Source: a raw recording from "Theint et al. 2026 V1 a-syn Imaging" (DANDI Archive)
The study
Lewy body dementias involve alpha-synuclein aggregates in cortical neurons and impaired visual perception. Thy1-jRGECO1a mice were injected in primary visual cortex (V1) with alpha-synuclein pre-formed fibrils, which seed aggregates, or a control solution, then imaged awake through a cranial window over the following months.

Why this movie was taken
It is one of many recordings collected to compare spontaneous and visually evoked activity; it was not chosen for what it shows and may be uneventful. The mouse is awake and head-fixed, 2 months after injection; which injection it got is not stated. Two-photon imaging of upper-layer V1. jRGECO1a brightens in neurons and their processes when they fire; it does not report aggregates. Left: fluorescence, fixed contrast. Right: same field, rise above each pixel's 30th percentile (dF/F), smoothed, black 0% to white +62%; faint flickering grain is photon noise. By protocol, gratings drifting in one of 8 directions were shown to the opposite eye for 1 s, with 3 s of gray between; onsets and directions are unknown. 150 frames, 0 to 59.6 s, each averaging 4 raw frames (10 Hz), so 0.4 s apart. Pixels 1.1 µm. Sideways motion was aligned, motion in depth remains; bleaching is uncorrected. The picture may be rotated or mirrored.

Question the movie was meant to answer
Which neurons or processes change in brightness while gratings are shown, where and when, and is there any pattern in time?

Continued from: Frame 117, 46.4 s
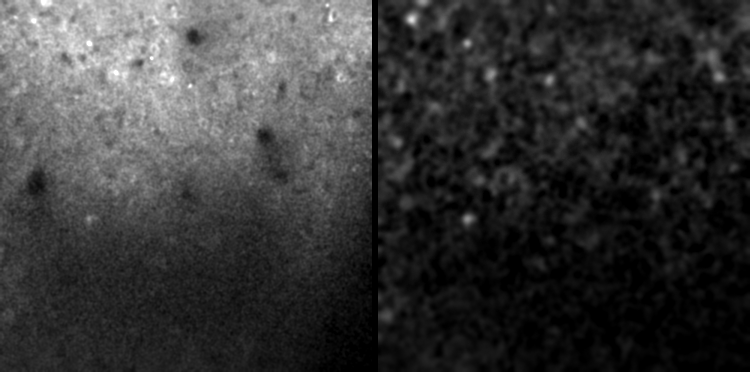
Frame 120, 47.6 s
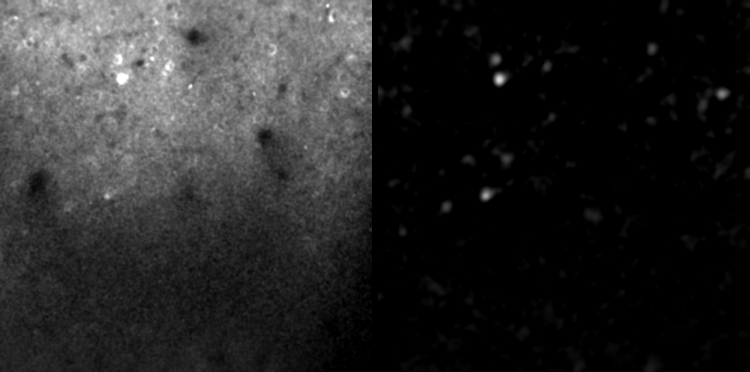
Firing passes rapidly among neighbouring neurons as the shared rise ends and neuropil sinks again. One cell bursts at 46.8 s; at 47.2 s a second, about 55 µm away, fills while the first is still bright; and at 47.6 s a third, some 20 µm from the second, becomes brightest. The first two are the pair that burst together at 19.2 and 41.2 s, now for a third time. The third is the neuron that led at 39.6 s beside the same ring-shaped neighbour. Small sets of cells are thus recurring, and their repeated closeness in time favours shared input or local connections over chance, though the order varies. The third rises while surrounding signal falls, so spikes explain it better than focus. The first two fade with their bodies still visible, consistent with calcium clearance.

A neuron at the dim tissue's edge appears at 47.2 s and persists, with a short raised extension, perhaps a dendrite. It is not the cell bright there at 46.4 s, which had faded by 46.8 s.

Neuropil stays lifted at 46.8 s, then falls below rest by 47.6 s. With its rise at 45.6 s, it brackets the response expected near 46 s. The dim tissue moves with it, as V1 neuropil often does over large distances (PMC5519560).

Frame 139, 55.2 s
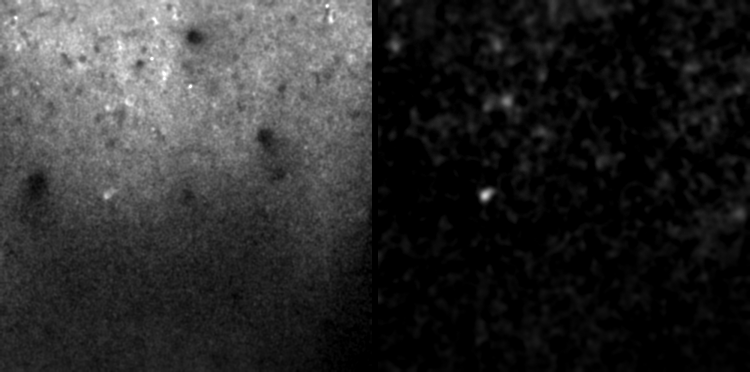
The network passes from brief local bursts through another field-wide dip to one neuron firing strongly. At 48.4 s the ring-shaped cell that fired at 47.2 s brightens again, and by 48.8 s its usual partner, about 60 µm from the leader of 47.6 s, is raised more than its surroundings, so both probably fired once more. The former leader has faded.

A weak lift appears at 50.0 s, where the 4 s spacing predicts a response, but it is only about 3% above rest. By 51.2 s everything, including dim tissue, falls about 10% below its usual level. Vessels and constant specks stay sharp, so a real drop in neuropil activity is more likely than movement. The neuron at the dim tissue's edge is briefly raised at 51.6 s, and at 52.8 s the former leader and several scattered cells are modestly raised, probably through renewed firing.

At 55.2 s the neuron at the dim tissue's edge returns strongly with its short extension, probably a dendrite. Its rise far exceeds the sparse, weak neuropil lift, favouring another burst.

Neuropil climbs from below rest at 53.2 s to about 5% above at 54.0-54.4 s, on the expected beat. It is diffuse and without a strongly active cell, as a response carried mainly by dendrites and axons could be.

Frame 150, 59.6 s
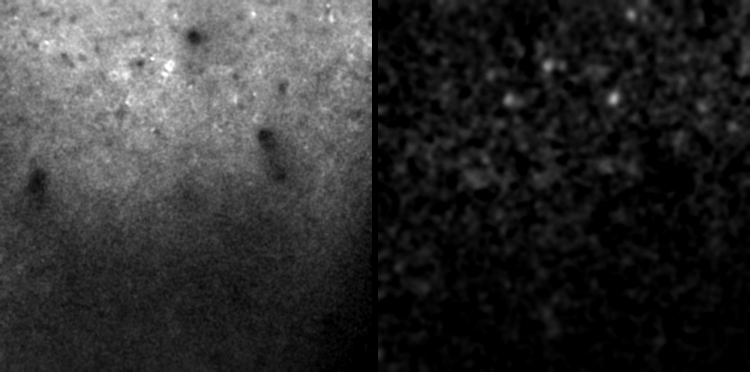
The network passes through another field-wide dip into a final modest rise with a few neurons active. The neuron at the dim tissue's edge loses its signal by 55.6 s, probably because its burst ended and calcium cleared. At 56.4-57.2 s almost everything, dim tissue included, falls below its usual level, by about 9% at its lowest, while vessels and constant specks stay in view, so neuropil activity probably dropped.

At 58.0 s the neuropil has climbed back above rest, a step of more than 10% from the dip, diffuse and without a strongly active cell. By 58.8 s it is concentrated in the bright tissue with several raised neurons, more like local firing. At 59.2 s the neuron that led at 8.0, 31.2 and 36.8 s bursts again with an immediate neighbour, then falls by 59.6 s. Another cell strengthens through 59.6 s, consistent with continuing spikes, but two vessel patches join as a dark band and the specks blur, so the plane has shifted and newly raised cells remain uncertain.

The step at 58.0 s again suits the 4 s spacing. Across the movie, a weak rise near this phase recurs in nearly every cycle, so a grating response is likely, carried by changing neurons and mixed with larger spontaneous or arousal-linked activity. Without stimulus times it remains unproven.

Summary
Upper-layer V1 excitatory neurons brighten when spikes admit calcium that binds jRGECO1a, then fade within a fraction of a second as calcium clears (half-time 0.1-0.2 s in Thy1-jRGECO1a V1; PMC6181368). Neuropil reports their packed dendrites and axons together. Over 60 s, small, recurring sets of neurons fired inside intermittent shared rises, clearest at 5.2-7.6, 10.0-10.8, 18.0-20.0, 34.0-34.4 and 37.6-38.8 s. One neuron led at 4.4, 5.6, 7.6-8.8, 31.2, 32.4-33.6, 36.4-37.2 and 59.2 s. A pair about 55 µm apart burst together at 19.2, 41.2 and 47.2 s.

The tissue also moved in depth, most clearly near 6.8, 18.4, 31.6, 32.8, 35.6, 46.0 and 59.6 s, when small constant specks blurred; some appearances and losses then are ambiguous. Field-wide dips at 23.6, 27.2, 28.4, 40.4, 43.2, 45.2, 51.2, 53.2 and 57.2 s came with the specks mostly sharp, so they are probably real falls in neuropil activity.

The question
The movie answers partly. Neuropil carries a weak 4.0 s rhythm, about 7% from trough to peak, cresting 2.0-2.4 s into each 4 s (near 2, 6, 10 ... 58 s). It rose at that phase in 14 of 15 cycles, all but the first, and the rhythm survives allowance for depth. Some neurons follow it, notably one across the field active near 6, 10, 14, 26, 34 and 38 s. The same mouse's spontaneous recording lacks this rhythm, and other grating recordings show it strongly, so it is very probably the grating response, here weaker than the irregular activity around it. The repeated leader and the recurring pair do not keep this time. Exact onsets, direction preference and any alpha-synuclein effect cannot be judged.

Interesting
1. One neuron led repeatedly, often with little neuropil rise and off the 4 s beat. It could have strong selective input, an arousal link or raised excitability. The bursts are fairly certain, its identity probable and the cause a guess. Test with volumetric imaging, stimulus and running records, and later aggregate staining of the same cell.

2. The same two neurons burst together three times, and at 47.6 s a third neighbour followed. Shared input or tuning, or a local connection, could explain this. Recurrence is clear; the order within each event is not, given 0.4 s sampling. Test with faster imaging, shuffled event times and single-cell optogenetic stimulation.

3. Several dips followed shared rises within about 2 s. Inhibition after strong excitation, or a change in arousal, could lower neuropil activity; V1 neuropil is known to fluctuate together over at least 200 µm (PMC5519560). Bright specks held their brightness, against beam, focus or blood changes, but no calcium-insensitive marker was imaged. Test with pupil and running records plus a second fluorophore.

